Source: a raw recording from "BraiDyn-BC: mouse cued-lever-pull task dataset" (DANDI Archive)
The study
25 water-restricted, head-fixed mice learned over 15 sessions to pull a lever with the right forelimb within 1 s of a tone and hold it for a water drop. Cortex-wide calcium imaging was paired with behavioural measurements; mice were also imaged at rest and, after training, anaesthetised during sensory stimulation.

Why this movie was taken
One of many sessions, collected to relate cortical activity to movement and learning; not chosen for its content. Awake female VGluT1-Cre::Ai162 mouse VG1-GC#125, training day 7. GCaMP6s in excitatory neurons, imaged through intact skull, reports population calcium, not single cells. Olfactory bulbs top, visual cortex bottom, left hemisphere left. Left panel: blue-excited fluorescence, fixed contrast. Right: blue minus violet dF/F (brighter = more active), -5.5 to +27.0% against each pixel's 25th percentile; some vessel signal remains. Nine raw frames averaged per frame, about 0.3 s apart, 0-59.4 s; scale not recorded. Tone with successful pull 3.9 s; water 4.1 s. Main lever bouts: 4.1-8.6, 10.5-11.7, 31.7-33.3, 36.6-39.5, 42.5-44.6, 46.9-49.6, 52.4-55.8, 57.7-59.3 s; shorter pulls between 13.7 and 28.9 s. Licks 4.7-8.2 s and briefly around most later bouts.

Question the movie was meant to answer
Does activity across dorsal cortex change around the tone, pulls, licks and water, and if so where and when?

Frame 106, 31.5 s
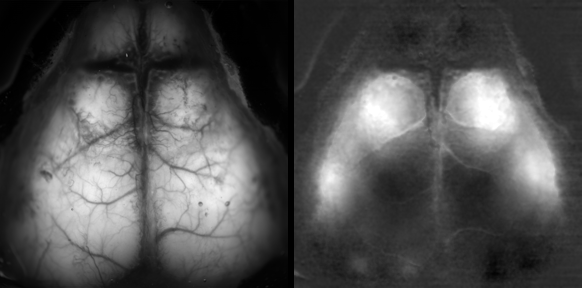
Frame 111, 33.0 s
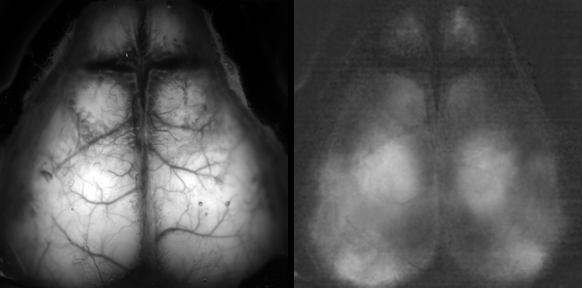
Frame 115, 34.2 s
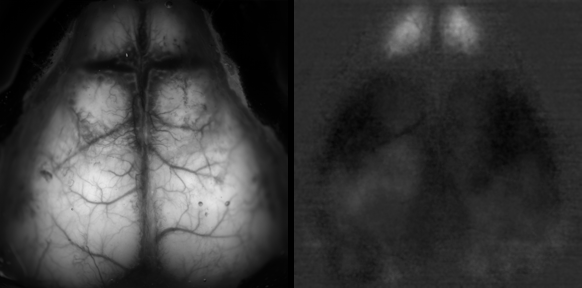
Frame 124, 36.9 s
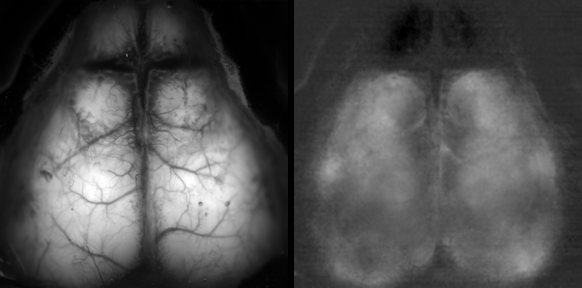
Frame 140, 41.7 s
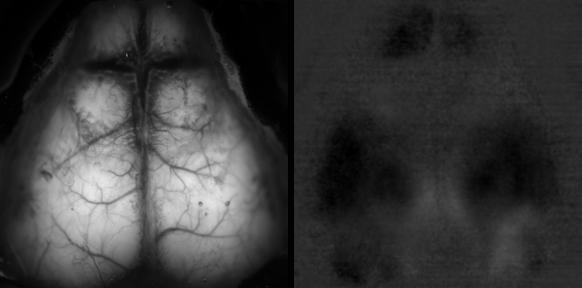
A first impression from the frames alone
Two different cortical patterns launch apparently similar pulls. At 31.5 s the surge occupies lateral frontal cortex and an arc into lateral somatosensory cortex, while retrosplenial and posterior cortex stay low. At 42.3 s the frontal peak is more medial and posterior, left stronger, and retrosplenial and posterolateral areas rise with it while the lateral somatosensory band just behind frontal cortex is weaker. Both frames are close to bout onset and both have licks nearby. The difference suggests separate initiation routes: perhaps a lick-led action with strong face drive, and a limb- or body-led action with broad association recruitment. The notes describe both frames but mostly treat them as one frontal-first sequence. Different sampling phase relative to onset could contribute.

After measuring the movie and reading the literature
Rare midline cortical start to a lever pull
In this one-minute clip, 8 of 13 pulls with licking showed a burst in front and side brain areas probably tied to mouth and face, while 1 of 13 began along the midline and rear side; similar maps appeared 5 times in two of three other mice, and nothing shows that they reflect a different kind of pull.

The decisive tests could not be run: no 30 Hz frames, paw, face or pupil video were available. Those that could be run on the proposed cause came out negative. Lick lag and pull duration do not predict map type over 56 bouts, and the two patterns have no consistent order in the 7 of 68 bouts containing both.

What is seen is solid. At 31.5 s activity fills anterolateral frontal cortex and a lateral arc, while retrosplenial and limb cortex stay near baseline. At 42.3 s the frontal peak lies about half as far from the midline, is stronger on the left, and retrosplenial cortex and a more posterior lateral focus rise too. Both maps survive in blue-only intensity, without image shift or duplicate frames; the first is slightly clipped. They are the two largest one-frame jumps of the clip, so extremes were compared.

Both frames begin 0.2 s before logged pull onset, with lick contact logged at the pull. Unequal sampling phase is therefore an unlikely cause, although 0.3 s averaging could hide a shorter stage. The first bout never moves nearer to the second map; the second drifts towards the first over 0.6 s.

The lateral map occurs in 8 of 13 lick-accompanied bouts; four fit neither map well. It also follows one isolated lick before the first tone and pull, which fits orofacial drive and published tongue-jaw maps. The midline map begins 1 of 13. With correlation and regional geometry combined, it recurs 5 times in two of three other mice, all near pulls, once on day 10 in this mouse away from a pull, and in 0 of 46 rises under anaesthesia.

Several results go against two discrete types. Weak and intermediate forms surround other bouts. As a plain template the midline frame matches 11 of 85 rises in other mice, below the median of 14 for this clip's frames. Neither pattern is clearly more pull-locked than rises in general, 102 of 153.

My reading is a common orofacial-sensorimotor activation and an occasional medial frontal-retrosplenial-lateral one, perhaps from arousal or an unlogged movement: the source paper says retrosplenial and auditory areas share time courses with pupil dilation. A continuum is a serious rival. Aberrant GCaMP-line events are a minor one.

The source gives pull-aligned averages, not single-pull types. The nearest opened paper already reports retrosplenial-parietal and sensorimotor motifs around movement onset. What remains new is descriptive: such maps seen at single pulls with equal logged lick timing.

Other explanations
1. One continuum of onset maps with varying amounts of the same components, or a common sequence whose early stage varies in strength, ~20%. For: intermediate and weak B-leaning frames. Against a fixed sequence: only 7 of 68 bouts in five movies contain both patterns, B first in 3, A first in 2, same frame in 2.
2. Different uninstructed movement, posture or arousal (whisking, startle, orienting) beside the same pull, ~15%, or as the cause behind the best explanation. Needs pupil, face and paw video; not available here.
3. Two initiation routes, lick-led (A) against limb- or body-led (B), ~8%. For: lick contact is brief at B (42.5 s only) against 31.7-32.3 s. Against: pull-lick lag is 0.0 s in both bouts; over 56 bouts lag against rB-rA gives rho 0.20, p 0.15 (uncued only 0.29, p 0.06, n 43), pull duration rho 0.09, p 0.53.
4. Aberrant brief large synchronous events of GCaMP6 lines, ~5%. For: both frames are amplitude outliers and the same mouse shows a +36.8 one-frame jump at 37.5 s on day 10; published events are bilateral, anterolateral, >10% dF/F. Against: movement timing, A's geography recurs at ordinary amplitude, B is not anterolateral, source paper reports none. 0.3 s frames cannot measure event width.
5. Haemodynamic, motion or display artefact, <2%.

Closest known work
Nearest: PMC12871110 (opened, passages): CNMF motifs in resting mice; motif 3 runs over lateral to medial somatosensory and motor cortex, motif 10 is parietal-retrosplenial, and associative motifs 5 and 10 are preferentially active 1 s before movement in wild-type. Same: associative/retrosplenial and motor motifs around movement onset. Left as new: only that such maps can be seen at single lever pulls with equal logged lick timing; a small descriptive addition.
PMC9671502 (opened, passages): self-initiated lever pulls under wide-field imaging; average pre-pull activity becomes stereotyped and licking, paw movement and pulls are highly correlated. Differs: decoding and averages, no onset-map types in the passages read.
PMC8285666 (opened, passages): jaw/tongue motor and sensory areas and ALM in licking, widespread delay activity largely ascribed to movement. Supports reading A as orofacial; different task.
PMC10120783 (opened, passages): internally and externally driven locomotion starts have different cortical maps and M2 connectivity. Different movement.
PMC5604087 (opened, passages): aberrant large brief events in GCaMP6 lines; used as a rival.
PMC12307678 (source, opened).
PMC13313688 and PMC6859494 were seen only as search results.

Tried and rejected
Tests the claim needs and their state: (a) 30 Hz frames aligned to video-scored paw and tongue: cannot be run here. (b) Pupil/face video for arousal: cannot be run. (c) Lick lag and pull duration against map type: run, not significant. (d) Order of B and A within bouts: run, no consistent order (3 B first, 2 A first, 2 same frame, of 68 bouts), so the claim that B generally hands over to A is dropped. (e) Specificity: correlation alone passes 4 of 46 anaesthetised rises; adding ROI geometry gives 0 of 46, but geometry alone passes 15 other awake rises, several with rB near or below 0. (f) Pull-locking: against circular shifts A, B and all rises cluster near pulls (26/41, 7/8, 102/153), but B and A are not clearly above the 67% for all rises, so pull-specificity is not shown. (g) Template generality: frame 142 is below the median template.
Cross-mouse registration was a bounding-box affine placed by eye, so matches are approximate. Clustering into two groups was not attempted with 13-15 bouts; B would be a singleton in this clip.

